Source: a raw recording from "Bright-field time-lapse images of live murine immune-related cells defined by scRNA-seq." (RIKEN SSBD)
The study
The depositors filmed single live mouse cells in bright field, then isolated each with an automated cell picker and profiled it by single-cell RNA sequencing, which gave its type. One set covers three cell lines (T cell, leukemia, hematopoietic progenitor); the other covers primary peripheral blood mononuclear cells (CD4+ T, CD8+ T and B cells).

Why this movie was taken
It is one of many single-cell recordings pairing label-free images with a sequencing-defined type. It was not chosen for any event. It shows one primary blood CD4+ T cell; no treatment, stimulus or control is recorded, and medium, temperature and substrate are unknown. Nikon Ti2-E inverted microscope, 20x objective, one focal plane. Grey levels are optical contrast and depend on focus; there is no reporter. 30 frames, 1 min apart, 0 to 29 min; field 32 x 32 µm, 0.08 µm per pixel after 4x bicubic enlargement (originally 0.32 µm), so fine detail is limited. Contrast is fixed; no frames were dropped or averaged. The crop appears re-centred on the cell (inferred), so travel cannot be read.

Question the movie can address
What do the cell's outline, size, position in the crop and internal texture do over 29 min, if anything?

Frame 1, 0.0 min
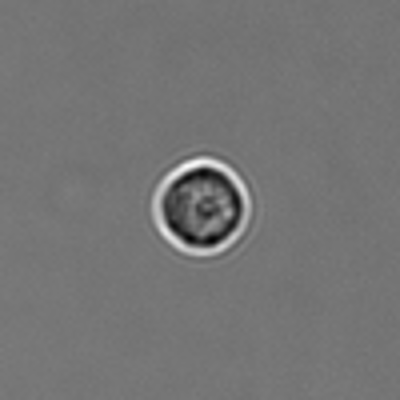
This CD4+ T cell is in the compact, rounded state typical of a resting blood lymphocyte: about 6.2 µm across inside its bright refractive rim and 7.1 µm at the crest of the rim, with no lamellipodium, uropod or bleb. The outline is slightly angular rather than a perfect circle, so the cortex may not be evenly tensed, though at this resolution that is a weak hint.

From other work, a resting CD4+ T cell is mostly nucleus, wrapped in a thin shell of cytoplasm holding a few mitochondria and lysosomes. Beneath the membrane, cortical actin, tied down by ERM proteins and tensed by myosin II, keeps the cell round and carries short microvilli too fine to see here; active ERM proteins help keep resting leukocytes symmetrical (PMC7073024). Chemokine, integrin ligand or antigen would normally break this symmetry, polarising the cell to crawl or form a synapse; none is recorded here.

The mottled interior, with a small dark ring-like spot off centre, probably reflects clumped chromatin and perhaps a nucleolus, or an organelle lying over the nucleus; without a label, focus alone could produce similar texture. The sharp, unbroken edge fits an intact cell but does not prove viability. The next 29 minutes test whether it stays quiescent, polarises, swells or deteriorates. The crop follows the cell, so travel can be judged only against the faint background pattern behind it.

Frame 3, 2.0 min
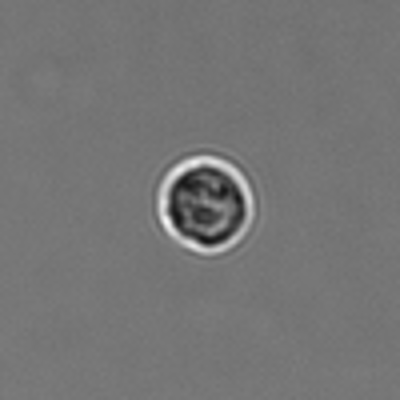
The T cell stays rounded and unpolarised, but it is not stationary. The faint background pattern slides past it by about 3.5 µm in the first minute and 6 µm in the second, so the cell is travelling, or being carried, without a front or rear. Slow medium flow carrying a loosely attached cell is the likeliest cause; a drifting stage could look the same, but crawling at this speed would normally need a polarised cell.

Its surface also changes. At 1 min its upper-left margin is flattened, and by 2 min that margin has rounded out while a shallow dent lies on the lower left, beside a slight bulge. Local changes in actomyosin tension could do this, but a slightly irregular cell turning over would also present a different profile. The small difference in width is too slight to call a volume change.

Inside, the small ring-like spot loses its form by 1 min, and by 2 min broader dark patches lie on either side of a paler band. Chromatin is unlikely to be remodelled this fast in a resting cell; more probably the cell or its nucleus rotated, organelles moved across the nucleus, or the focal plane shifted. A cell this loosely held could easily turn, but one plane cannot separate turning from active shape change.

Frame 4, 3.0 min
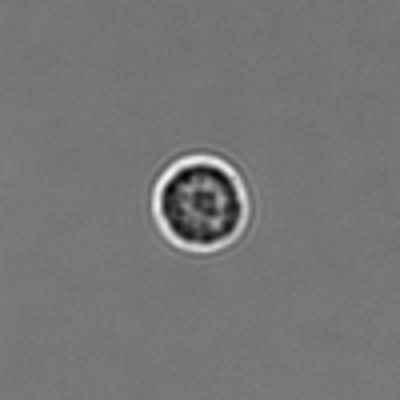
The T cell has lost the lower-left dent within a minute and is again nearly round, so that deformation was not the start of a lasting front or rear. The only irregularity now is a faint flattening and slight corner on the upper-right flank, where the bright rim narrows. Its overall diameter is essentially unchanged, which gives no sign of swelling or shrinkage.

A tensed actomyosin cortex would pull a shallow dent smooth on this timescale, but a dent rolled out of profile would vanish just as fast. The interior has rearranged too: the two dark patches and the pale band between them are replaced by one blotchy dark area near the centre, ringed by paler spots. Outline and texture changing together fits whole-cell turning somewhat better than cortical activity alone, though organelle movement or a focus shift remains possible. The central patch cannot be matched confidently to the ring-like spot at 0 min.

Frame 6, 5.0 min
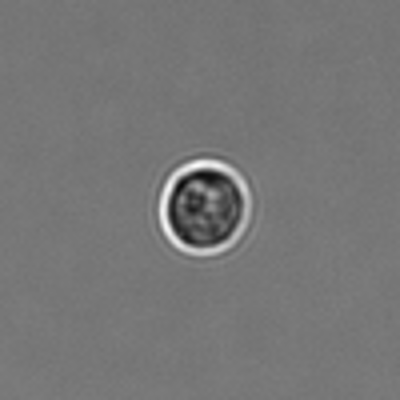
The T cell deforms its edge again and then smooths it, still without forming a lasting front or rear. At 4 min its outline is more angular, with a flattened lower-right flank and a shallow notch beside a blunt bulge at its base; by 5 min both are gone and the cell is a smooth, very slight oval. Like the dent at 2 min, this one relaxes within about a minute.

The dark central patch stays near the middle from 3 to 4 min, and the texture around it matches best if the interior has turned about 40° in the image plane. A turn of that kind would keep the patch central, but it could not by itself create a notch that was absent at 3 min. The cell, or its nucleus, therefore probably turned while brief, local changes in cortical tension buckled the edge. By 5 min a compact dark spot lies left of centre. If it is the same structure, it moved about 1 µm, perhaps as the nucleus or cell turned; the softer internal contrast means a focus change could contribute.

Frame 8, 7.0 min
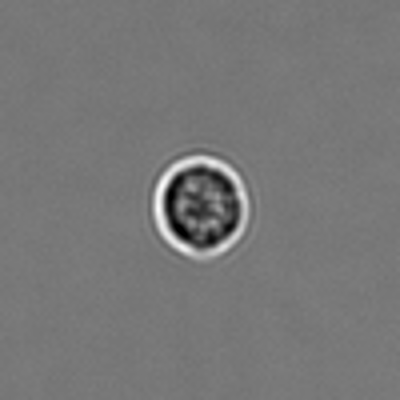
The T cell keeps reshaping its edge over these two minutes, but it still has not committed to a front or a rear. At 6 min its upper-right flank flattens and the rim there carries a faint nick. By 7 min the cell is a slightly angular oval, about half a micrometre longer than at 5 min, with blunt corners at the top and base. Uneven cortical tension could draw a round cell out this way. A tilted, slightly oblong cell would look much the same, and the length gain is too small to show swelling or polarisation.

The interior rearranges again: the compact dark spot becomes diffuse at 6 min while another appears on the opposite side, and by 7 min a branched dark patch lies among paler spots. A nick is also visible at 7 min, farther down the right flank. If it is the same feature, the cell may have turned slightly, or the dent may have travelled along the cortex. The darker inner margin at 7 min suggests that height or focus changed too, so the texture cannot settle which.

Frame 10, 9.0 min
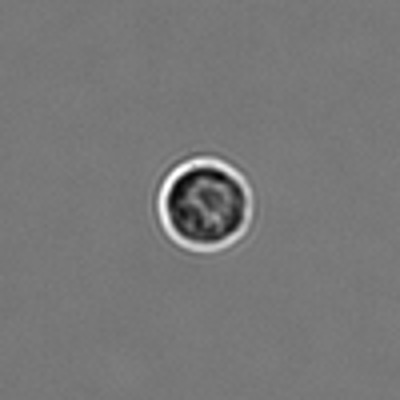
The T cell gives up the elongation it showed at 7 min and rounds up again, so that stretch was not the start of polarisation. At 8 min it is already about as wide as it is long, but its upper-left flank has flattened beside a blunt corner at the top. By 9 min that flank is curved again, leaving only a slight flattening on the upper right. A cortex whose tension varies locally and then evens out would behave this way. The cell shortens from 7 to 9 min without ending up wider, so it probably grew taller or an oblong cell tipped; a real volume loss cannot be claimed.

Inside, a dark patch ringed by paler spots at 8 min gives way to two dark areas separated by a pale band at 9 min, a layout recalling 2 min. That would suit a turning cell or nucleus re-presenting a similar face, but the resemblance is loose. The faint nick now near the top cannot be matched to the earlier ones, so it shows no steady rotation.

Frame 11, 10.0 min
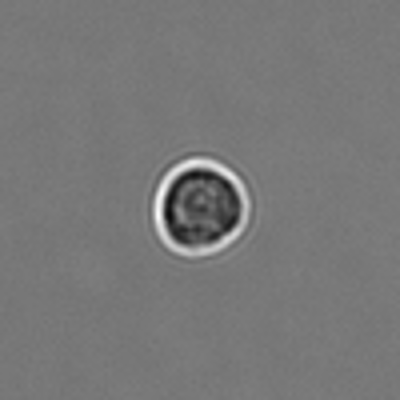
The T cell loses its round profile again and becomes a blunt, rounded triangle. The upper-right flattening from 9 min persists and deepens, while a new flattening with a shallow inward dent appears on the lower right, leaving a broad corner between them. Locally higher cortical tension, or weaker outward support, on those two flanks could shape the cell this way, as could tilting of an uneven cell. The corner is not a lamellipodium: the rim stays continuous and no thin sheet extends from it. The cell is only about 0.3 µm longer, which does not show swelling.

The lower-right flank also flattened at 4 min, but with the cell possibly turning, this need not be the same patch of cortex. Inside, the two dark areas give way to a paler ring around a dark centre, with a dark band near the base. The ring may trace part of the nucleus, but the softer contrast makes a height or focus change an equally plausible contributor.

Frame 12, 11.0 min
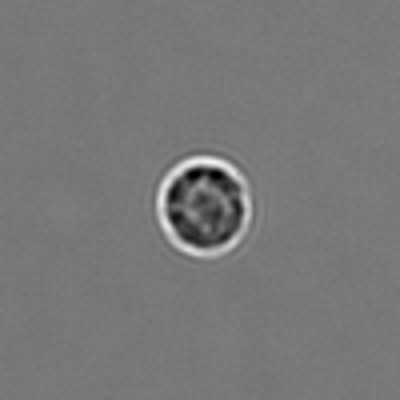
The T cell exchanges its blunt-triangular profile for another uneven one within a minute. The lower-right dent and the corner beside it are gone, but the cell is now an upright oval, about 7.4 by 6.9 µm at its rim, and departs from a circle nearly as much as before. The 10 min shape was therefore a transient deformation that gave way to a new one, consistent with shifting cortical tension or an uneven cell tipping. A shallow nick remains on the upper-right flank, where the rim was flattened before, so this irregularity may have narrowed rather than disappeared; no protrusion grows from it.

The interior still has a pale ring around a darker centre, now with pale spokes separating dark patches beneath the rim, most strongly at the top. At about 3.5-4 µm, the ring looks small for the outline of a lymphocyte nucleus, weakening my earlier suggestion that it traces the nucleus. Chromatin in quiescent mouse T cells is known to be condensed mainly at the nuclear edge (PMC11164909), which could produce such a pattern, but sharper contrast suggests a focus or height change may simply be revealing it.

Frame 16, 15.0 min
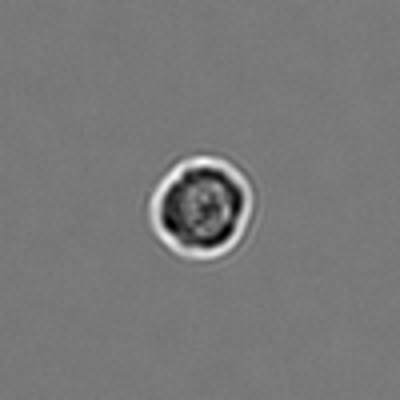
The T cell keeps buckling its edge, and the irregular site changes each minute without any part becoming a lasting front. It is widest from side to side at 12 min, has a blunt shoulder at the top at 13 min and a small point at the base at 14 min, then turns knobbly at 15 min. Separate indentations on the upper-left and lower-right flanks now coexist with flattening elsewhere. A smooth, rigid oval tipping over would not gain such dents, so this favours local cortical actomyosin activity, although turning of an already lumpy cell could contribute. Despite its dents, the cell covers about a tenth more area at 15 min than a minute before, its largest profile so far. Flattening in depth would do this without any gain in volume, and no bleb or thin sheet is evident.

At 14 min a compact dark ring with a paler core appears right of centre, recalling the spot at 0 min; one persistent nucleolus or organelle moving through focus could explain both, but identity is unproven. By 15 min it is an irregular dark patch within a paler central zone. That zone resembles the 11 min ring, though focus could produce it too.

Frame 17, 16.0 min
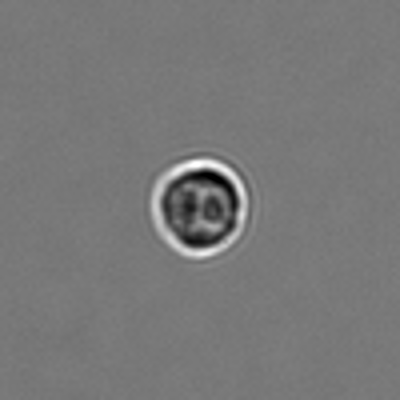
The T cell smooths its surface again: both indentations seen at 15 min are gone, and it is nearly round, with only slight flattening low on the right flank and a faint nick in the rim below it. It is about 0.3 µm narrower and 0.2 µm shorter in the image. Water loss is not needed to explain this, since a cell rounding up in depth would also shrink in profile. Losing dents on separate flanks together suits a cortex evening out its tension. Turning could still hide some, and the cell moved about 13 µm against the background in this minute, so it is clearly free to turn.

Inside, the irregular patch gives way to two dark bodies either side of a pale band. The right-hand one is an oval ring with a slightly paler core, close to where the ring lay at 14 min. This recurrence modestly strengthens the case for a persistent structure moving through focus. A nucleolus is possible, as ring-shaped nucleoli are known in resting lymphocytes, but at about 1.5-2 µm it seems large even allowing for blur. Clustered heterochromatin, prominent in mouse nuclei, or an overlying organelle could also explain it.

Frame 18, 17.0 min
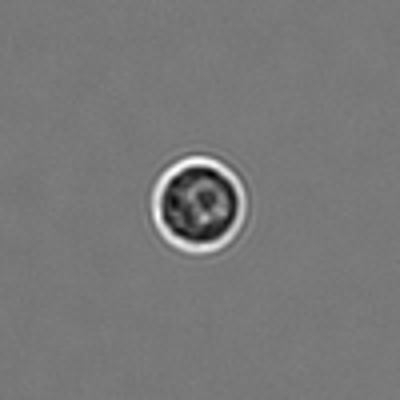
The T cell stays rounded through this minute, its surface among the smoothest so far. The low right flattening and nick are gone, leaving a slight flattening on the upper right, and the profile is about 0.25 µm smaller each way, less than one original pixel. The cortex is probably holding nearly even tension, with no sign of a front, rear or bleb, although the cell moves about 12 µm against the background.

The interior still shifts while the outline barely changes. A dark body about 1.5 µm across, probably the oval ring seen at 16 min, has moved about 0.6-0.7 µm, mostly around the cell's centre and only about 0.2 µm toward it. It now lacks a clear pale core and sits in a pale surround. The left-hand dark body gives way to two patches, one lower and one nearer the left edge. The right-hand body rising while dark material on the left lies lower suits a turn of roughly 30° in the image plane, by the whole cell or its nucleus, better than a roll toward one side. Separate organelle movement or a focus change remains possible. The body's likely persistence supports a real structure, but not its identity.

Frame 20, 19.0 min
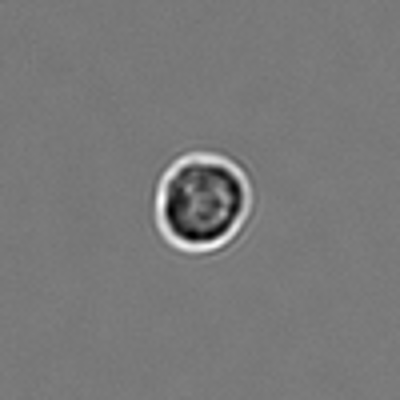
The T cell ends its smooth spell and deforms again. At 18 min its right flank flattens in two facets that meet at a blunt corner, while a shallow bulge about 0.3 µm high appears at the lower left. The rim is broader and fainter at that bulge, and the dark interior does not follow it outward. This is the closest the cell has come to a small bleb, in which pressure pushes membrane out over weakened cortex; a low ruffle or an out-of-focus edge would look similar. The interior keeps much the same layout and orientation from 17 to 18 min, so the cell did not simply turn an old lump into view. By 19 min the rim there is distinct again, but that end still stands out, and the cell is oblong along the same axis, with its upper-left and lower-right flanks flattened. This is one of the few deformations to outlast a minute, yet it is not a stable front or rear.

The cell moves 14 and then 12 µm against the background in these two minutes. Little turning in the faster one means it is carried or slides rather than rolling steadily along the surface. By 19 min a dark ring with a greyer core lies near the centre. It may be the earlier dark body, but the lower internal contrast suggests a height or focus change, so the link is weak.

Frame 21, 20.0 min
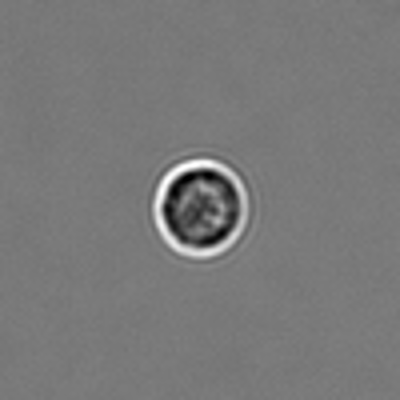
The T cell pulls itself smooth again within a minute. The flattenings on its upper-left and lower-right flanks at 19 min are gone, leaving a nearly circular, very slightly tall profile with no bulge or protrusion. Its long axis shortens by about 0.2 µm and its area hardly changes, so rounding up explains this without volume loss. The more even rim and clearer surrounding fringe fit a more nearly spherical cell, though a focus change would enhance both.

Inside, the dark ring opens into a branched dark patch. A pale arc along its right side, including a bright spot low on the right, lies in roughly the same place relative to the cell's centre, but the interior as a whole resembles its 19 min state no better than it resembles unrelated moments. The arc is therefore too weak a landmark to show that the cell did not turn. Cortical tension evening out and dents turning out of view both remain possible, and a small height or focus change could also have removed the ring, which leaves its identity unresolved.

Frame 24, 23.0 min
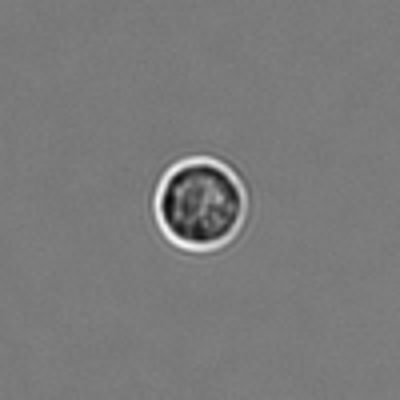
The T cell runs through another round of slight buckling and relaxation without polarising. At 21 min its upper-right and lower-left flanks flatten, leaving a blunt corner on the right. By 22 min that corner has softened and the cell is slightly tall, and by 23 min it is nearly round again, with a mild upper-right flattening. Fluctuating cortical tension still explains this well, though some turning is possible. Its height is at most about 0.3 µm less than at 20 min, roughly one original pixel, so volume loss cannot be inferred.

Inside, a compact dark ring about 1.4 µm across appears lower left of centre at 21 min, spreads into an irregular patch at 22 min, and is followed by a longer dark oval left of centre at 23 min. These may be views of one body in a rolling nucleus or drifting through focus, but the larger oval could equally be a different structure. A pale band now separates it from a spoked area at the lower right, so the pale arc of 20 min did not last as a landmark.

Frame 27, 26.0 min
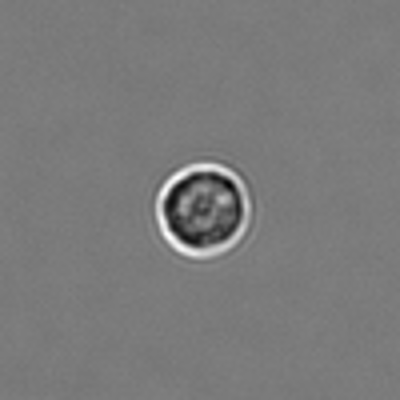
The T cell goes through two of its stronger deformations, then rounds up again without polarising. At 24 min both lower flanks flatten, and a blunt bulge between them has a pale interior that lacks the usual dark margin. Like the 18 min bulge, it could be a small bleb filled with clear cytoplasm; blebs in other cells are drawn back over 1-2 min (PMC4632591), which fits its loss by 25 min, although local defocus could look similar. At 25 min the upper-left flank is dented beside a broad lobe at the lower left, and the cell is about 0.4 µm wider than at 23 min. By 26 min the lobe has drawn in and only a faint upper-left flattening remains.

From 25 to 26 min, a bright spot at the upper right and a central dark patch keep nearly the same places relative to the cell's centre while the outline relaxes. This is the closest interior match between successive minutes in the movie so far, with no more than about 10° of turning, although the cell moved about 7 µm against the background. Turning therefore explains this recovery poorly, which favours the cortex pulling itself smooth. The dark patch now shows a paler core, so the ring can sharpen without moving, probably through focus or height; its identity remains unknown.

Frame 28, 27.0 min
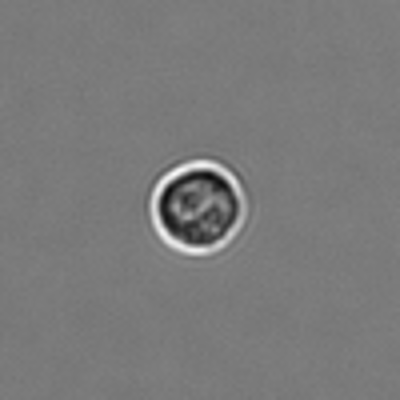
The T cell buckles again, mildly and still without polarising. Its upper-left flank, dented at 25 min and only faintly flat at 26 min, flattens more clearly, while the upper-right and lower-right flanks straighten to leave blunt corners at the top and right. The return to the upper left over three frames could mean that one patch of cortex is staying tense or weakly supported, but a shallow flattening is far from a stable front or rear. The rim is broad and faint at the right corner, but this side has been the faintest through most of the movie, so uneven optics probably contribute and no weak cortex need be assumed. The cell is about 0.1 µm wider and 0.15 µm shorter, too little to show a volume change.

The interior changes more than the outline: a pale diagonal band now separates a dark patch at the upper left from a mottled one at the lower right, and the upper-right bright spot is gone. If the upper-left patch is the 26 min central body, it moved about 0.6 µm, so some cell or nuclear rolling probably contributes here, as the cell moves about 12 µm against the background. Similar two-sided layouts appeared at 2, 9, 16 and 23 min, but focus changes prevent firm matching.

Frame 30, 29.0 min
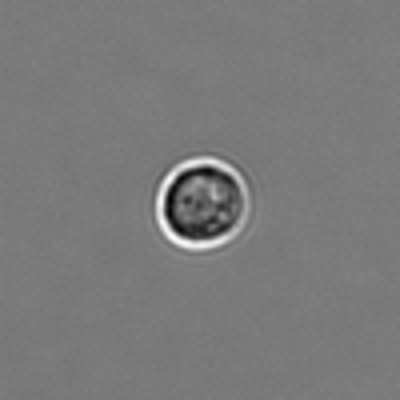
The T cell makes one more abrupt deformation and largely recovers, ending the movie rounded and unpolarised. At 28 min its upper-right flank is dented beside a blunt bulge on the right, about 0.3 µm high, where the rim is thin and the interior grey without its usual dark margin. A small bleb over weakened cortex is possible, but defocus could look similar, and the rim has been faintest on this side through most of the movie, so its faintness at 27 min does not mark a weak spot. By 29 min the bulge has drawn in, but the right flanks stay slightly flat and the inner margin there is still pale. From 27 to 28 min the upper-left dark body shifts by 0.2-0.6 µm, depending on which part is matched, and the rest of the interior matches poorly, so turning cannot be excluded.

By 29 min two small dark spots replace that body; a focus or nuclear shift could explain this, and its identity stays unresolved. Over the whole movie the cell travels roughly 220 µm against the background along an almost straight course, without ever forming a front, so it was probably carried rather than crawling. Its projected area ends about 5% smaller, too little to separate shrinkage from a focus change. A restless outline on a drifting, unpolarised cell suits a resting cell, but does not prove viability.

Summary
A resting CD4+ T cell is known to stay round because myosin-tensed cortical actin, tied to the membrane by ERM proteins (PMC7073024), squeezes a thin cytoplasm around a large nucleus. This cell begins compact and unpolarised (0 min), then repeatedly dents, flattens or bulges, usually smoothing within one or two minutes. It becomes bluntly triangular at 10 min and knobbly at 15 min, is nearly circular at 16-17, 20 and 23 min, and shows possible small blebs at 18, 24 and 28 min before ending rounded at 29 min. The irregular site keeps moving, and no lasting front, rear or thin sheet forms. Meanwhile the background slides past the cell at a median of about 7 µm/min, fastest at 15-19 min, so it is probably a loosely held cell carried by slow flow. Fluctuating cortical tension probably drives the shape changes, most clearly where the interior keeps its layout while the outline changes (17-18 and 25-26 min). Elsewhere turning contributes: the interior appears to turn about 40° from 3 to 4 min and perhaps 30° from 16 to 17 min. Organelle movement and focus changes also alter the texture. The cell's behaviour fits quiescence, but neither activation state nor viability was measured.

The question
The movie answers much of it. The outline clearly fluctuates without the cell polarising: compare 0, 15, 20 and 29 min, with further deformations at 10, 24 and 28 min. Size drifts down slightly: projected area falls about 5% between the first and last five minutes, and the mean diameter from about 7.1 to 6.8 µm between 0 and 29 min. That is less than one original pixel, cell height is unknown and focus may contribute, so volume loss cannot be claimed. Position in the crop wanders by only about half a micrometre around its centre because the crop follows the cell. The faint background shows roughly 220 µm of nearly straight travel. Internal texture clearly changes, as 0, 7, 20 and 29 min show, but its cause remains only partly resolved without a label or focal stack.

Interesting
First, the cell travels far without polarising. Three other cells of the set, including a CD8+ T cell and a B cell, move in broadly the same direction, while two other CD4+ cells stay put. Passive carriage of unattached cells is the best explanation, with moderate confidence; stage drift is not excluded. Filming beads beside the cells, or coating the dish with ICAM-1, would test it.

Second, the cell's dents wander and mostly recover within minutes. This could reflect patchy actomyosin tension in an unpolarised lymphocyte. I am moderately confident, since turning also contributes. Faster imaging of actin and myosin reporters, with and without blebbistatin, would test it. The bulges at 18, 24 and 28 min have a weak or missing dark inner margin, and small blebs are possible, but defocus and a rim that is faint on the right through most of the movie make my confidence low. Membrane and actin labels in z-stacks, with a viability dye, could decide.

Third, a dark ring-like body recurs at 0, 14, 16, 19, 21 and 26 min. It could be one nucleolus, chromatin cluster or organelle turning through focus. I have low confidence in its identity and modest confidence that it persists. DNA, nucleolar and mitochondrial labels in three-dimensional time-lapse could decide.

